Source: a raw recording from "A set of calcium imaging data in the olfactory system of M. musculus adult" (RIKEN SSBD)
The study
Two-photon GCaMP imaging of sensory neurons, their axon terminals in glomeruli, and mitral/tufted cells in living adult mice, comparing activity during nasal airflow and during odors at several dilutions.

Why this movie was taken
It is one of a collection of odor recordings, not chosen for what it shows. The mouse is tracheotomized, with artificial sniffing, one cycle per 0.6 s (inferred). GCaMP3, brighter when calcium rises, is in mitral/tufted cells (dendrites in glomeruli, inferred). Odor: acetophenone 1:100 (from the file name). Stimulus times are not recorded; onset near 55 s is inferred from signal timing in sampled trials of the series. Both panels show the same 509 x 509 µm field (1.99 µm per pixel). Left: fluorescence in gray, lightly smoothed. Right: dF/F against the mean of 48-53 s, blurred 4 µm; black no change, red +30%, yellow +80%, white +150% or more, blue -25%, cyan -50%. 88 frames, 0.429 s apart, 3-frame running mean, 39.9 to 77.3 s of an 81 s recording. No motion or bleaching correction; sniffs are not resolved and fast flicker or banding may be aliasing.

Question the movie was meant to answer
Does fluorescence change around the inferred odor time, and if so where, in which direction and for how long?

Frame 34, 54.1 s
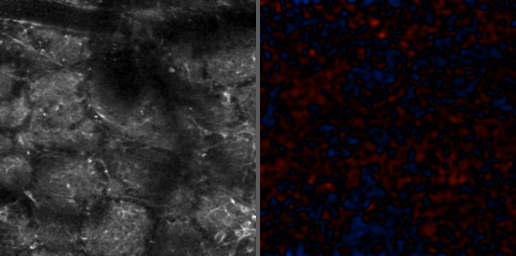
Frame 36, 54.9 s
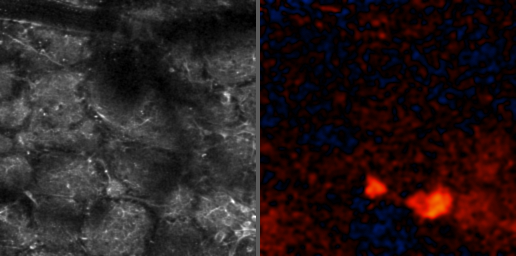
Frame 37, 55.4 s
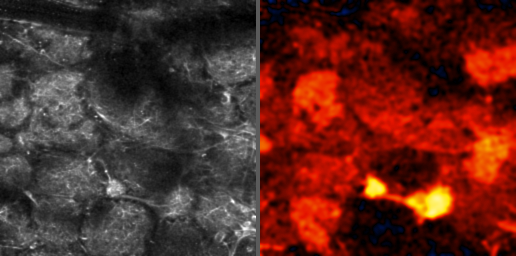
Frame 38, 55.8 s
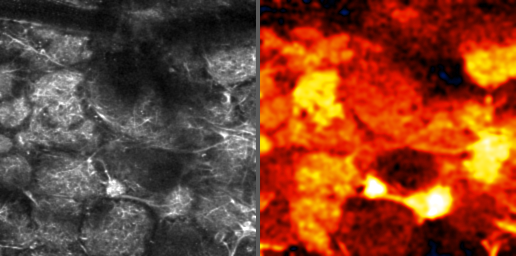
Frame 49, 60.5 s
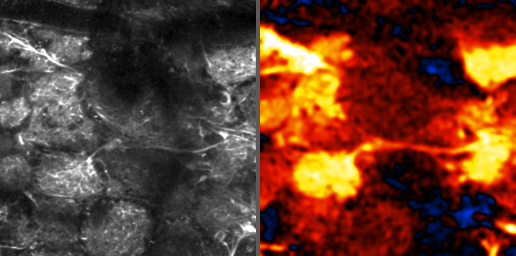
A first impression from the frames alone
The first and strongest responders are the first to shut off, while the odor still drives other glomeruli. Seen: both structures switch on at 54.9 s, about one frame before the rest, pass 130% by 55.8 s, then collapse. The larger is near 20% by 57.5 s and the smaller near 15% by 59.7 s, while other glomeruli hold near 100% until about 67 s. Known: high odor drive can desensitize receptors or push sensory axons into depolarization block, and strong input recruits presynaptic and periglomerular inhibition. Inference: these are the highest-affinity inputs, and a transient 'first-sniff' output code would put the most sensitive channel only at odor onset. The larger structure falls below baseline in and around it soon after, which favours active suppression over simple adaptation. The notes report the lead and the brief response in two repeat trials.

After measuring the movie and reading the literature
A brief flare within a long smell response
In all three trials with the same strong odor, one small smell-processing unit and a cell-like body that seems joined to it flared and faded within about one to four seconds, while four of eight neighbouring sites measured stayed bright for most of the roughly 12 seconds of odor; their apparent head start over the upper half of the picture comes largely from line-by-line scanning.

What is missing comes first: no lower dilution, sensory-axon signal or drug was available, so the cause of the brief response is untested. All counts come from one pair of structures in three trials of one field.

During strong acetophenone, much of this mouse olfactory bulb field lights up for about 12 s. Two structures low in the field, a small body (about 34 µm) and a larger patch (about 50 µm), flare to about +200% and then collapse [27]. Of ten regions measured, they are the first two to fall to half of peak in 3 of 3 trials. Four of eight comparison regions stay above half until 63-67 s, but the other four also fall to half by 57.2-59.6 s [32], so the two are the extreme of a graded field. Drift, clipping and the running mean do not explain the collapse [13, 32].

The two may be one unit. A thin process between them follows both time courses and not that of a sustained glomerulus, and only 3-6% of random best paths are as bright [31]. Their baseline activity is uncorrelated [13], so a tufted-like cell entering its glomerulus is an inference.

The lead is largely a product of scanning. Onset appears 0.32-0.41 s earlier at the bottom than at the top in 3 of 3 trials, against 0.43 s predicted by a top-to-bottom scan; offset slopes have the same sign [31]. After row correction the larger structure leads upper glomeruli by only 0.20, -0.04 and 0.08 s. It still leads the mid-left glomerulus in the same rows by 0.43, 0.17 and 0.30 s, but the thread-rich glomerulus is nominally earlier in 3 of 3 trials, with large noise [13]. 'First' is therefore not established. 'Strongest' holds for the small body, and for the larger only in dF/F and in two of three trials [9, 13, 32]. The fall of the larger structure below baseline during odor is present in trial 4, slight in the main movie and absent in trial 6 [27, 32], so it does not favour active suppression.

The best explanation is fast loss of excitatory drive to one glomerulus, at about 50%. In lower rows early goes with transient, but not consistently in the upper field [17]. PMC8059884, the nearest paper opened, shows glutamate input becoming highly adapting at higher concentration, with more adaptation in the most sensitive glomerulus, and calcium that follows glutamate [18, 22]. PMC11908152 links sensitivity to reduced output at high dose and attributes it to inhibition [25], so inhibition remains a serious rival.

The record has no paper text [5] and the probable source was not reachable [11, 14, 24]. Different adaptation side by side at high dose is known. What remains here is an example, and a warning that scan order can create apparent leaders.

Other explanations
1. Active inhibition of the tufted/mitral output while sensory input continues (intra- or interglomerular). For: L is below its pre-odor level in trial 4 and slightly in main; the thread-rich neighbour is below in 3 of 3 [32]. Against: L shows no undershoot in trial 6 [27, 32]; a fall below baseline can also come from reduced ongoing input (PMC8059884). About 30%.
2. Depolarization block of sensory neurons in a high-affinity channel. For: rapid collapse at 1:100. Against: no dilution series; in PMC7198493 such silencing is described in neurons lacking OMP, while control neurons kept firing. A subset of falling drive; about 10%.
3. A weak, non-preferred input giving only an onset response. For: L's baseline is low and its absolute change is not the largest in main [13]; 4 of 8 comparison regions are also early-falling [32]. Against: L is early for its rows. About 15%.
4. Raster-scan timing makes the lead. Supported for the lead over the upper field (onset slope -0.32 to -0.41 s per field, predicted -0.43) [31]; it does not explain the same-row lead over the mid-left glomerulus [13].
5. Drift, saturation, display scaling or the running mean make the collapse: rejected. Shifts are at most 0.15 px and clipping is small [13]; in a simulation the 3-frame mean leaves the half-fall unchanged and moves onset one frame earlier for all pixels alike [32].
6. S and L are separate, and the process belongs to only one of them or passes by: not excluded. Pre-odor activity is uncorrelated [13], and in trial 4 5.9% of random best paths are as bright [31].

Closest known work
Nearest, PMC8059884 (opened, passages): glutamate input to mitral/tufted dendrites; often sustained at low and highly adapting at higher concentration; a legend notes that the most sensitive glomerulus adapts more at high concentration while others facilitate; paired calcium matches glutamate. Same: different adaptation side by side in one field. Differs: direct input measurement, a concentration series, other odors, 4 s odor. Left as new here: only an example, a cell-like body and glomerulus that share the brief response during a 12 s odor.
PMC11908152 (opened, passages): more sensitive mitral/tufted glomeruli lose response at higher concentration; its model attributes this to inhibition. Differs: response size across concentrations, not decay over seconds.
PMC5890244 (opened, passages): strongest ligand of M72 gives an early excitatory transient in sister mitral/tufted cells. Differs: spikes within a sniff.
PMC12236928 (opened, passages): a short excitable window in mitral/tufted cells at the start of a sniff, then prolonged inhibition. Differs: sub-sniff time scale.
PMC7198493 (opened, passages): depolarization-induced silencing of sensory neurons lacking OMP. Differs: epithelial recordings, mutant.
PMC8474650 and PMC4585128 (not opened, abstracts only): bulbar and peripheral contributions to adaptation.
Lecoq, Tiret and Charpak 2009, 'Peripheral adaptation codes for high odor concentration in glomeruli' (not found by search [28]; cited in PMC8059884): title suggests the same phenomenon.

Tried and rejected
- Correction of my first report: I had read the offset slope as evidence against top-to-bottom scanning. In uncorrected frame times lower rows should appear earlier, and they do, at onset (3 of 3) and offset (same sign in 3 of 3, interval including 0 in main) [31]. The scan direction is therefore supported.
- Pre-odor correlation of S with L as proof of one unit: 0.16, 0.05, 0.06, uninformative; in trial 4 S correlated more with the mid-left glomerulus (0.45) [13].
- Link against random paths: 3.1%, 5.9%, 2.9% as bright [31]; suggestive, not proof.
- Early-transient association in the upper field: -0.49, -0.07, -0.19, inconsistent [17].
- The branch above S as part of the same cell: late/early ratio jumps from at most 0.1 near S to 1.2-1.8 further along, so unlikely [17].
- Running mean as cause of the collapse: simulated, rejected [32].

